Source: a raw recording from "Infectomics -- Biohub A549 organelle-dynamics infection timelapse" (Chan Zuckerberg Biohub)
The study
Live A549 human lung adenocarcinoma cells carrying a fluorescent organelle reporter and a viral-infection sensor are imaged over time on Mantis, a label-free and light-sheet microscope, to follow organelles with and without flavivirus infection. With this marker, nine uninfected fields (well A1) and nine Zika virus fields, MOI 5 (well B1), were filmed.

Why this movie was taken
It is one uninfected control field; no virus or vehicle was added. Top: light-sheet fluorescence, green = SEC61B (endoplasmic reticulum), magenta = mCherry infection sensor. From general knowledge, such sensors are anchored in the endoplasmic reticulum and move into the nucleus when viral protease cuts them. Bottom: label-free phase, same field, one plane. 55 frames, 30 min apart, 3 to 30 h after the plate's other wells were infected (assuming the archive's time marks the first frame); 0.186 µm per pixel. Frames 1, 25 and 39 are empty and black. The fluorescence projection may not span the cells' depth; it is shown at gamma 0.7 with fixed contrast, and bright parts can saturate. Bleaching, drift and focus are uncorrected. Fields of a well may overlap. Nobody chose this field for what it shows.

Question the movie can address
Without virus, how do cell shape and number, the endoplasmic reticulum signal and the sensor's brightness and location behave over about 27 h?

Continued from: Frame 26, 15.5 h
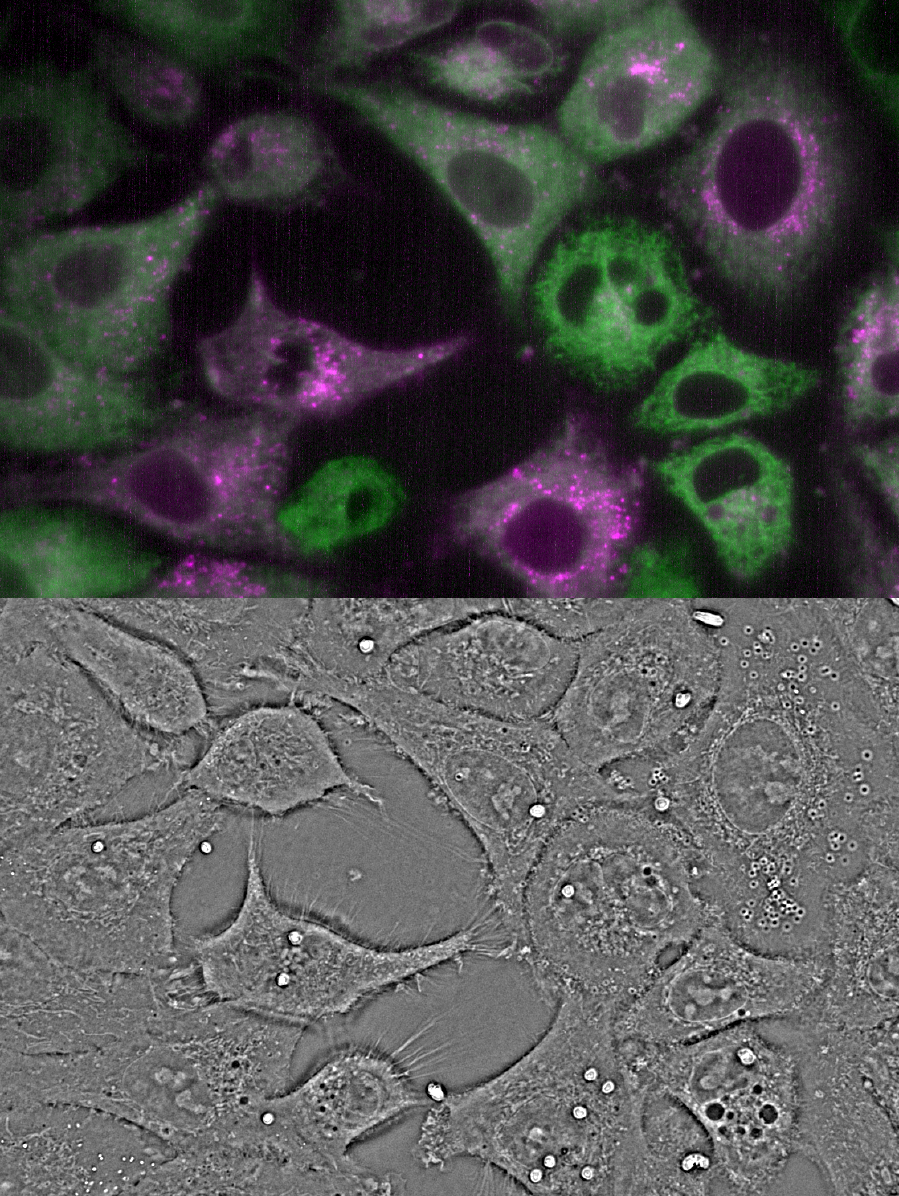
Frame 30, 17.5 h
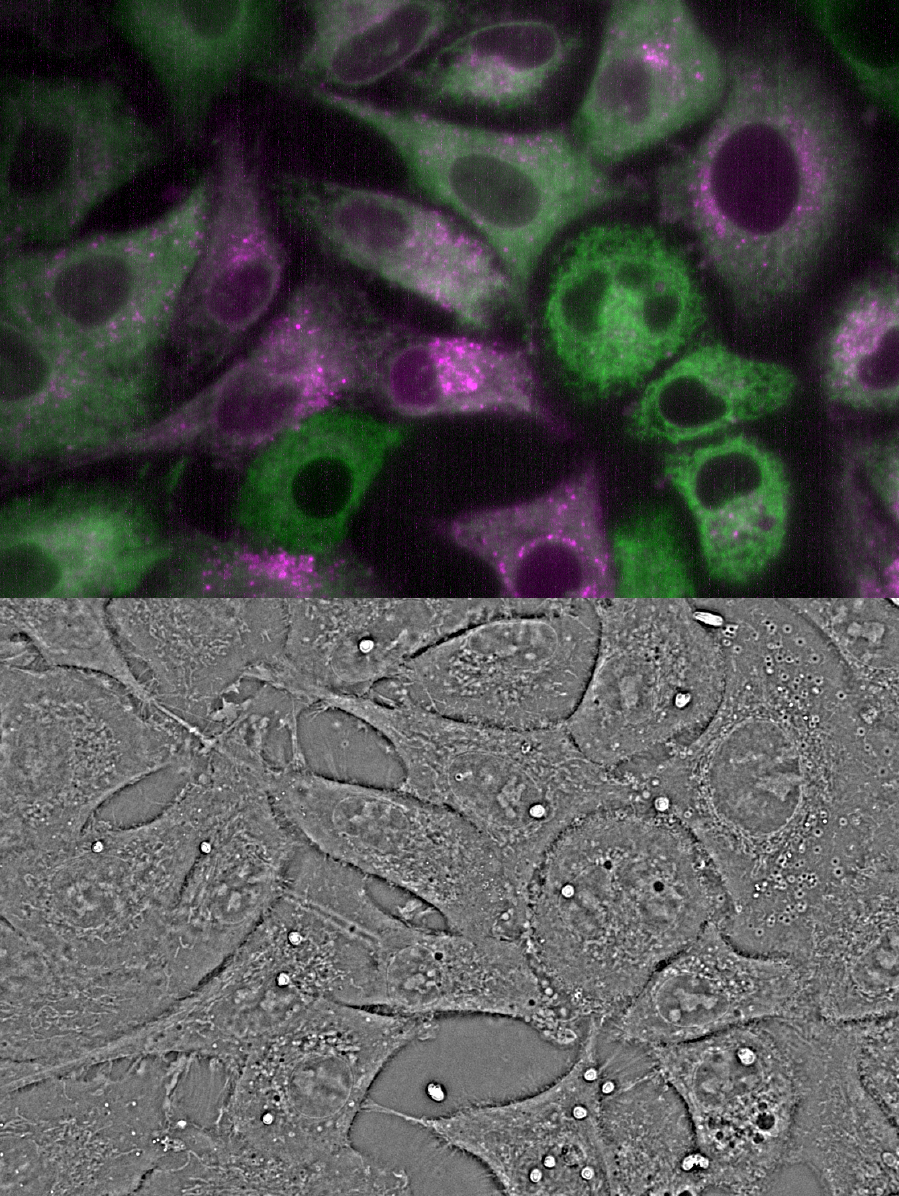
The triangular cell divides, confirming the suspected prometaphase. Its ragged, ER-poor chromosome zone at 15.5 h gives way to two compact daughters by 16.0 h. Most sensor puncta had lain on one side of that zone, and the daughter on that side inherits the larger share, so organelle position probably biased the partition. Both nuclei are smooth and well outlined by 17.0 h as the daughters spread. They move apart, one climbing along its neighbours, while a fine strand between them in phase could be a persisting bridge or retraction fibres.

One presumed daughter of the large cell above polarises, ruffling at 16.0 h and crossing the opening with puncta ahead of its nucleus. The third ER-bright cell flattens into a polygon. Together with a puncta-bearing neighbour, these spreading cells nearly close the upper opening, leaving the lower one.

The multinucleate cell stays undivided, supporting cytokinesis failure. At 16.5 h its lobes resolve into two kidney-shaped nuclei around shared ER, one per failed daughter, so it is probably binucleate. New nuclei carry faint mCherry but do not outshine cytoplasm, so cleavage remains unsupported even after mitosis.

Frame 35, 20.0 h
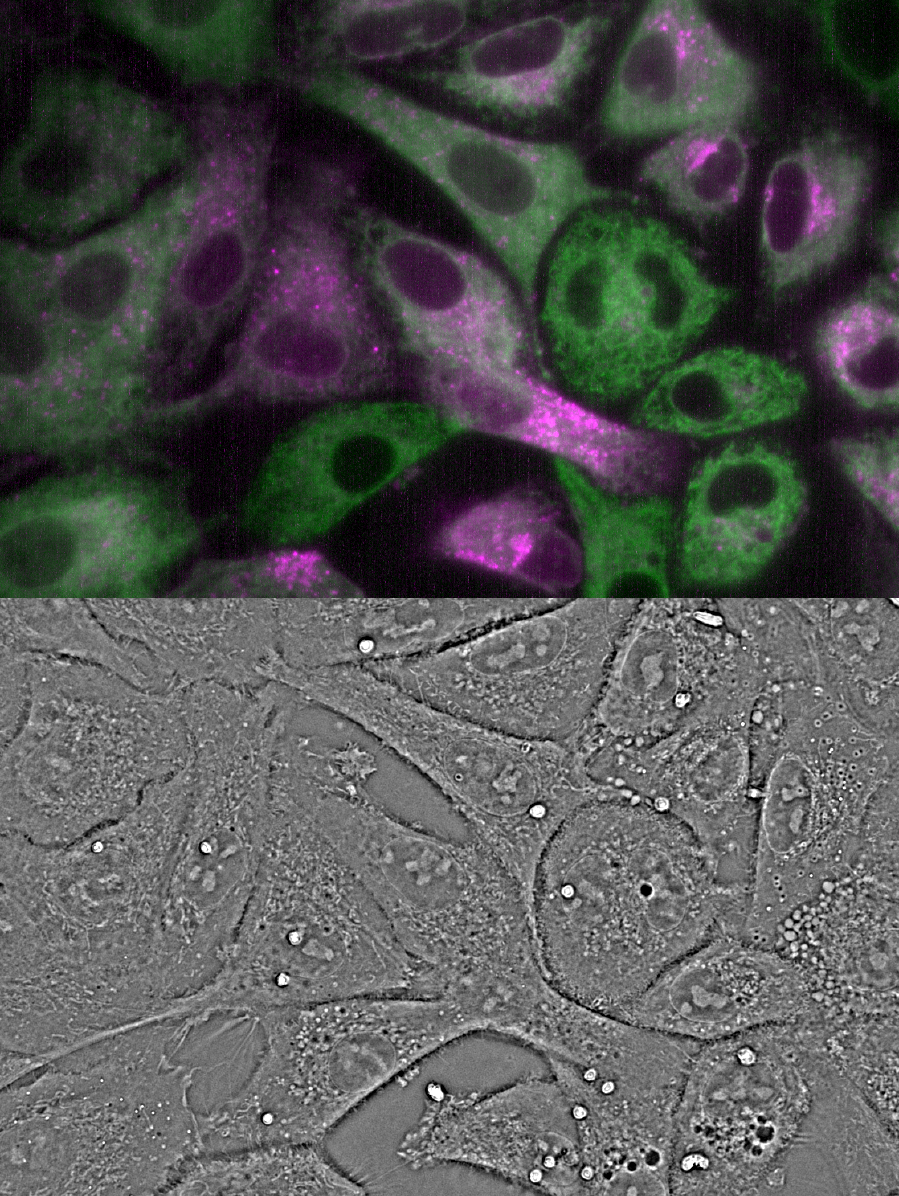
The large uninfected cell packed with ring-like vesicles divides, and quickly. It is still flat with an intact nucleus at 18.0 h. By 18.5 h it is round on radiating retraction fibres, its puncta interspersed with irregular ER-poor zones. At 19.0 h it is elongated and blebbing, as in late division, and two cells are distinct in phase by 19.5 h, when fluorescence is out of focus. By 20.0 h both have smooth nuclei, with puncta clustered on the sides facing away from each other. This suggests the puncta gathered around the former spindle poles, as early endosomes do at the onset of mitosis (PMC6163544). Many ring-like vesicles are no longer visible.

The triangular cell's gap-side daughter elongates with puncta ahead of its nucleus, bridging toward the SEC61B-bright cells, and the strand to its sister is gone. As neighbours shift, the upper opening enlarges again. A cell below rounds on radiating fibres by 18.0 h, blebs as it re-spreads by 19.0 h, and at 20.0 h has a dense cap of puncta beside its nucleus, much like the new daughters. A division partly outside the field is likely, although no sister is seen.

The multinucleate cell remains undivided. Sensor shows no nuclear enrichment, even in the new daughters.

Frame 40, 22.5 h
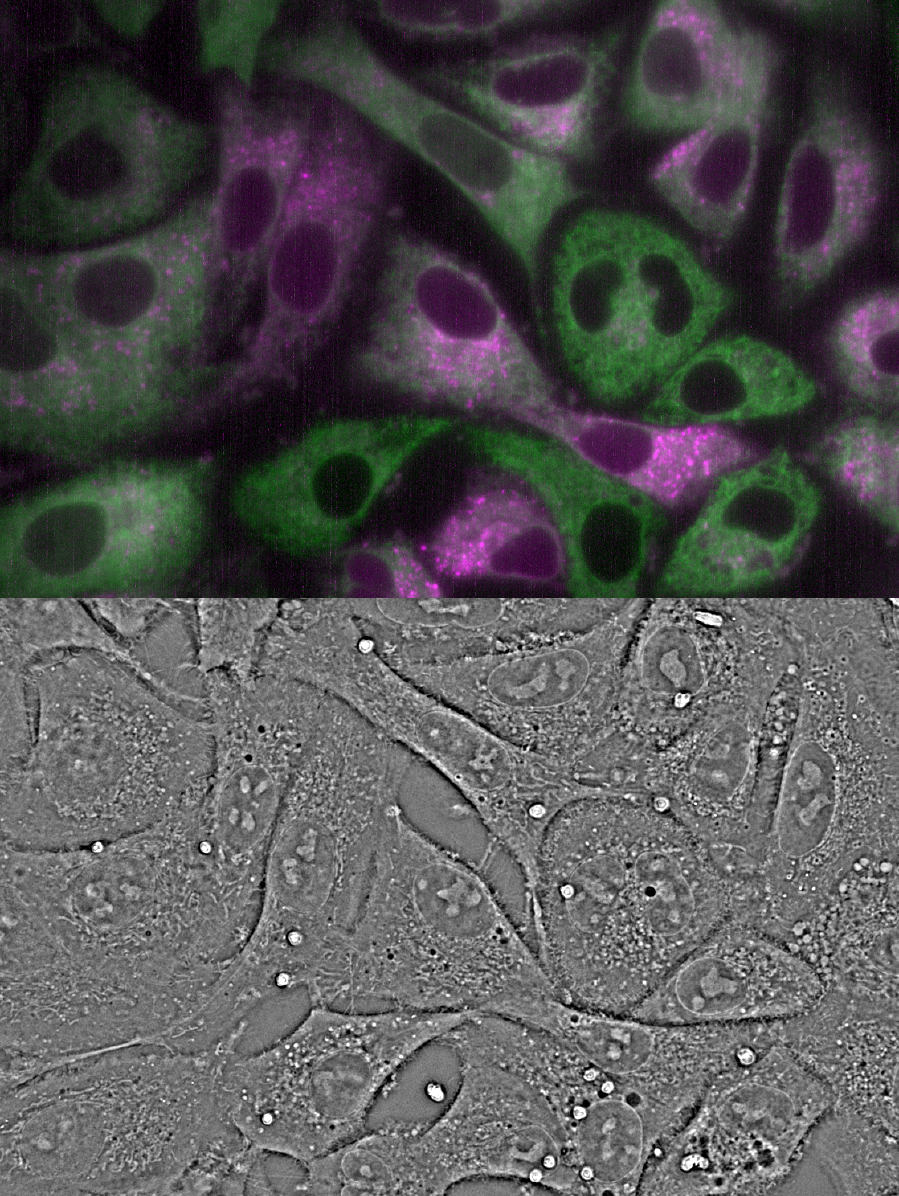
The gap-side daughter of the triangular cell keeps migrating through the sheet, squeezing between the SEC61B-bright cells. Its nucleus advances about 25 µm, with the sensor puncta always ahead and a thinning tail behind. An ER-bright cell extends into the space it leaves, meets another along the gap's upper margin, and the lower opening shrinks. Two mCherry-rich cells shift together into the upper opening, again closing space by spreading. One is the triangular cell's other daughter; the other came from the division across the gap.

The multinucleate cell keeps two kidney-shaped nuclei around shared ER and still has no boundary, so failed cytokinesis has probably left it binucleate. The nuclear hollows may face a common centrosome and Golgi region, though neither is labelled.

The vesicle-rich cell's daughters flatten, and their juxtanuclear puncta caps loosen, fitting return to interphase. A cell at the lower edge rounds at 20.5 h and later gives a small puncta-bearing cell, a probable division largely outside the field.

Nuclei look more sharply outlined as overlying SEC61B haze thins, probably with focus. Nuclear mCherry itself is steady and stays below the perinuclear level, so cleavage is still unsupported.

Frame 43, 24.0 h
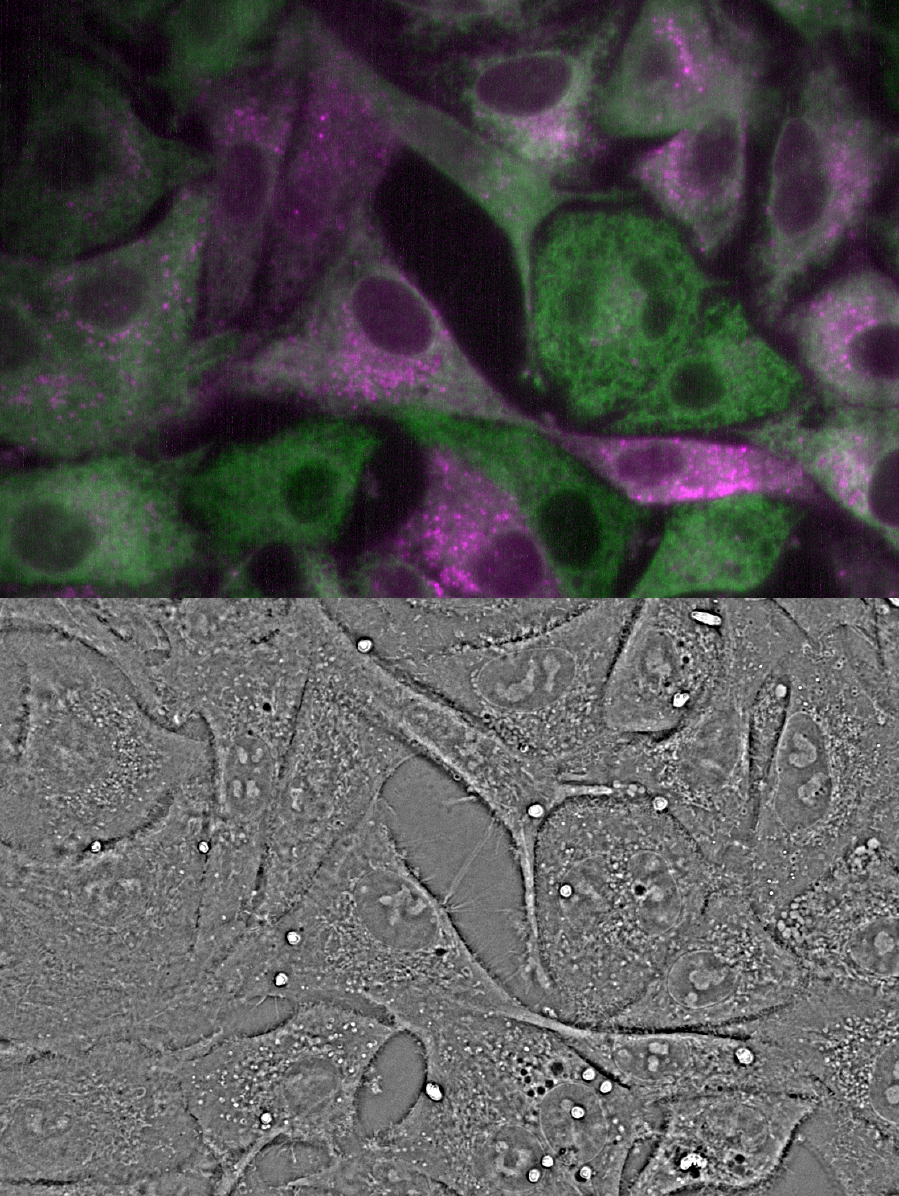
The sheet is still exchanging contacts rather than closing. The upper opening widens steadily as the large cell's daughter, which had crossed it earlier, draws back and the two mCherry-rich cells shift away. Fine retraction fibres now span the space, probably adhesions left behind by the withdrawing edges. Along the lower opening, the ER-bright cell that had met its neighbour pulls its pointed tip back by 23.0 h, so that contact was brief. The migrating daughter becomes a flatter, longer spindle, reaching the cells beyond with its puncta still ahead of its nucleus.

The small ER-bright cell spreads against the binucleate cell, closing the cleft by 23.0 h. Their ER then looks almost continuous, probably through overlap of thin margins; fusion is not shown. The clearer ER mesh and fading nuclear outlines are probably due to a focal shift toward flatter peripheral ER, not remodelling.

No new division is evident. Nuclear mCherry holds steady while SEC61B haze returns over the nuclei, so the outlines fade for optical reasons, and the sensor still gives no sign of cleavage.

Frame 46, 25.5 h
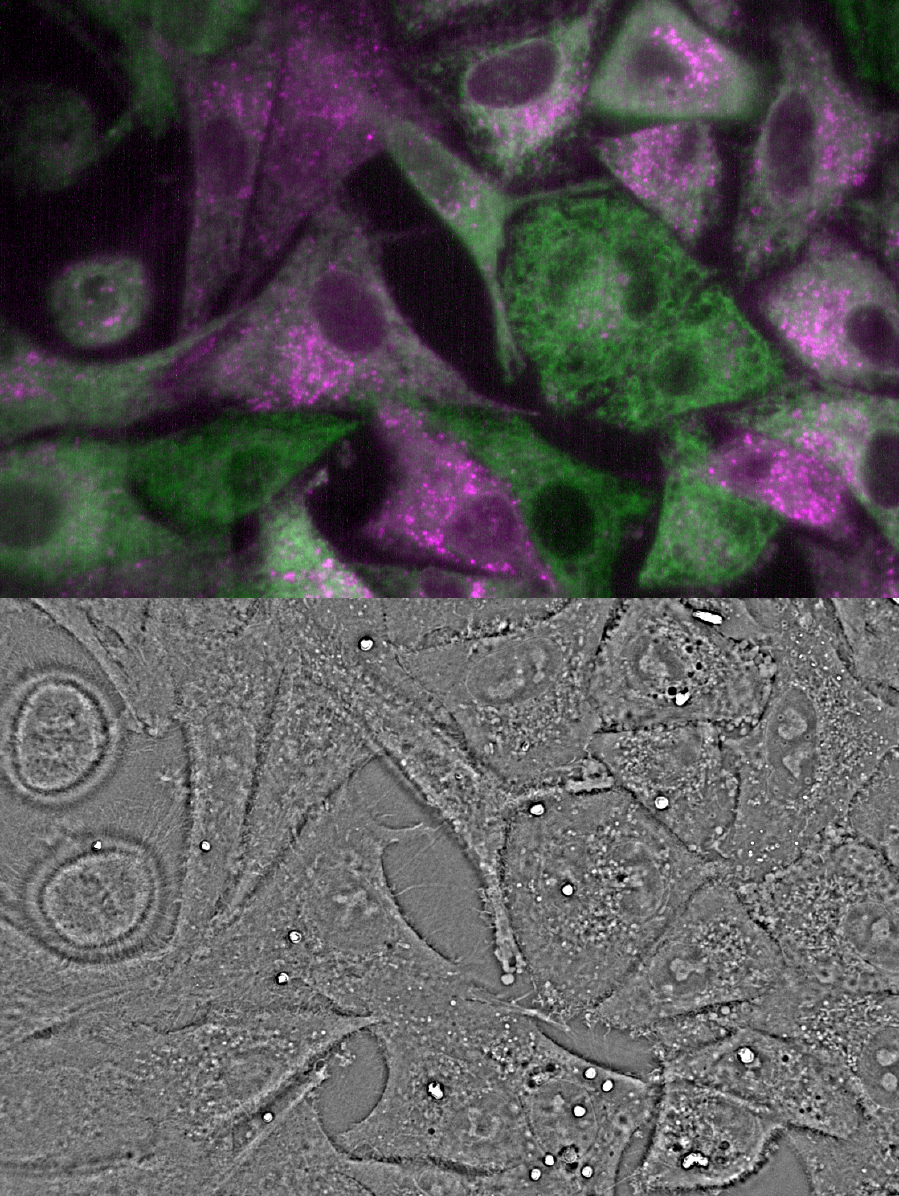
Two neighbouring uninfected cells round up, probably entering mitosis, so the sheet is still proliferating late in the movie. The upper one is already drawing in at 25.0 h, while the lower is still flat with an interphase nucleus. By 25.5 h both are compact domes, and fine radial fibres fringe the lower one. Its ER forms concentric layers around a curved ER-poor zone, probably where the chromosomes lie, and its sensor puncta sit around that zone. The near-synchrony would fit sisters, but their origin is unclear. Their rounding bares a wide area of substrate, while the large cell's daughter beside the upper opening shifts slightly in that direction.

The migrating daughter finally releases its rear. Its long tail shortens by 25.0 h, then it becomes a compact polygon, its nucleus having advanced about 20 µm. A slit opens behind it, into which the ER-bright cell below extends.

Phase still shows a boundary between the binucleate cell and its small neighbour, favouring overlap over fusion. Puncta and ER brighten together across the whole field, as they do in other fields at the same time, so this rise is probably an imaging change. Sensor cleavage remains unsupported.

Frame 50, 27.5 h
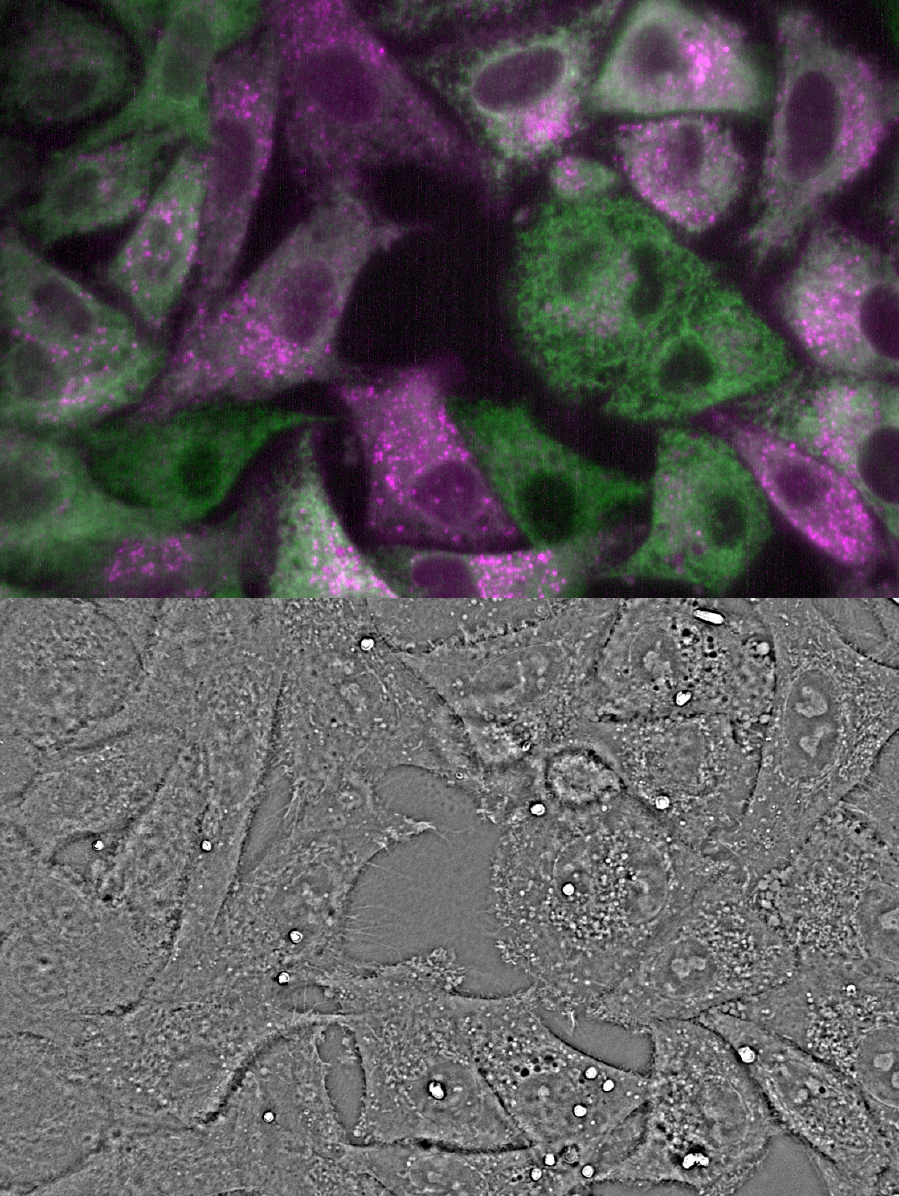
Both rounded cells complete division between 25.5 and 26.0 h, confirming the suspected mitoses. Four smaller bodies replace them, and puncta are visible in both presumed daughters of the lower cell. The daughters flatten quickly, with nuclei discernible in most by 26.5 h, and re-cover most of the bare substrate by 27.5 h, so rounding opened that space only temporarily.

A branched cell beside the binucleate cell then gives up its contacts. Still stretched at 26.0 h, it is a refractile oval by 26.5 h and a sphere by 27.0 h, leaving a wide opening. By 27.5 h a smaller round body remains, with a second refractile patch nearby. Mitosis is likely, but detachment or death is not excluded.

The large cell's puncta-bearing daughter, facing this opening, loses its long lower arm, while the mCherry-rich cell on the gap's lower margin ruffles into it from 27.0 h. A seam briefly separates the binucleate cell's ER from its small neighbour's at 26.5 h, further evidence against fusion. The new nuclei show no sensor enrichment.

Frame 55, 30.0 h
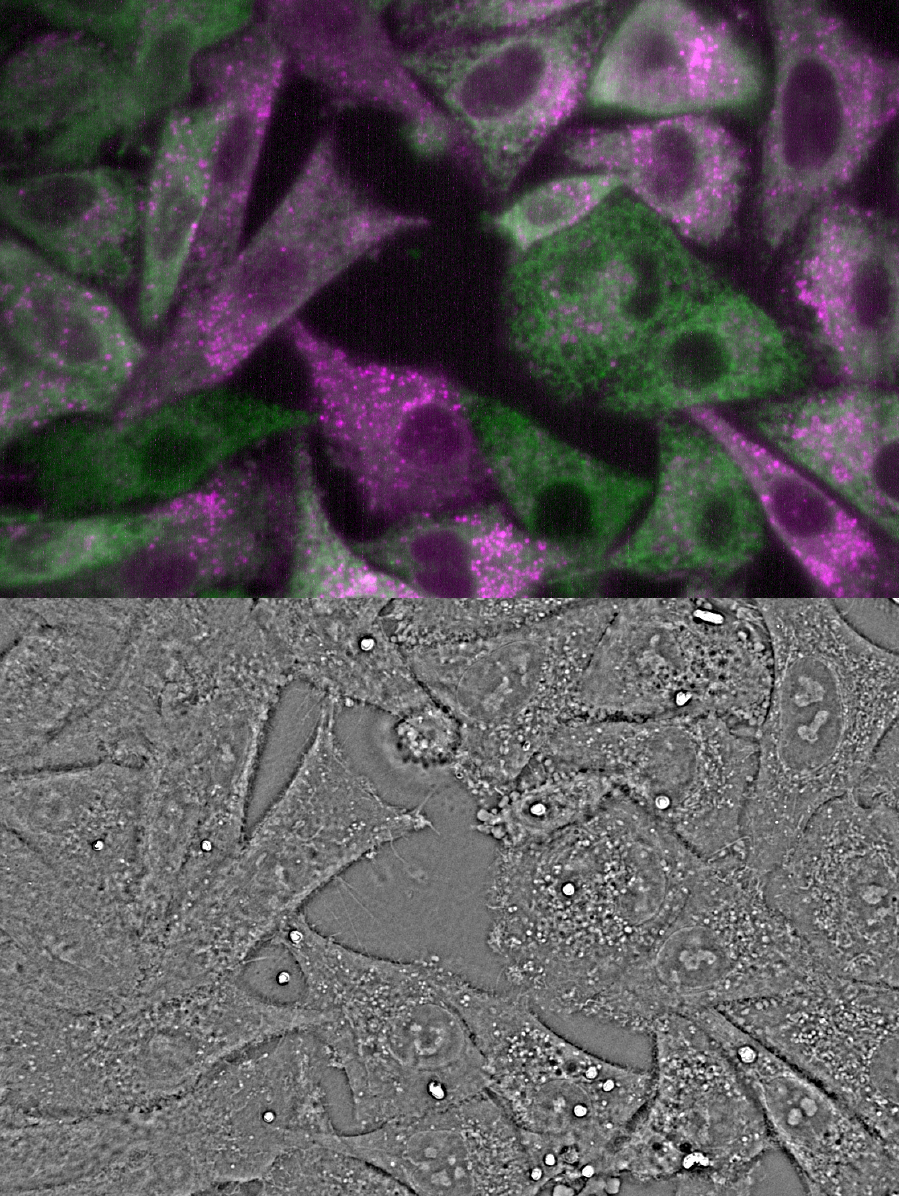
The branched cell's rounding at 26.5 h now looks like mitosis, with unequal outcomes for the presumed daughters. One flattens into an ER-bearing spindle against the binucleate cell by 28.5 h, with an outlined nucleus. The other tightens into a refractile sphere by 28.5 h and is still round at 30.0 h, overhanging the gap with only blurred ER, so it is probably poorly attached; whether it is dying is unclear.

At the lower field edge, an ER-bearing cell rounds at 29.5 h and an elongated, flat cell lies there by 30.0 h; division or brief retraction are both possible.

The large cell's daughter narrows between taut corners, while the mCherry-rich cell below sends a pointed arm toward it as its ruffling front smooths. The gap therefore persists despite repeated divisions. The binucleate cell remains undivided about 16 h after failed cytokinesis.

Across the movie, ER and puncta reorganise with division and migration, but the sensor never shows convincing nuclear accumulation. Most nuclei hold about 0.4-0.8 of the perinuclear mCherry level from start to end, giving a low-cleavage baseline for this field.

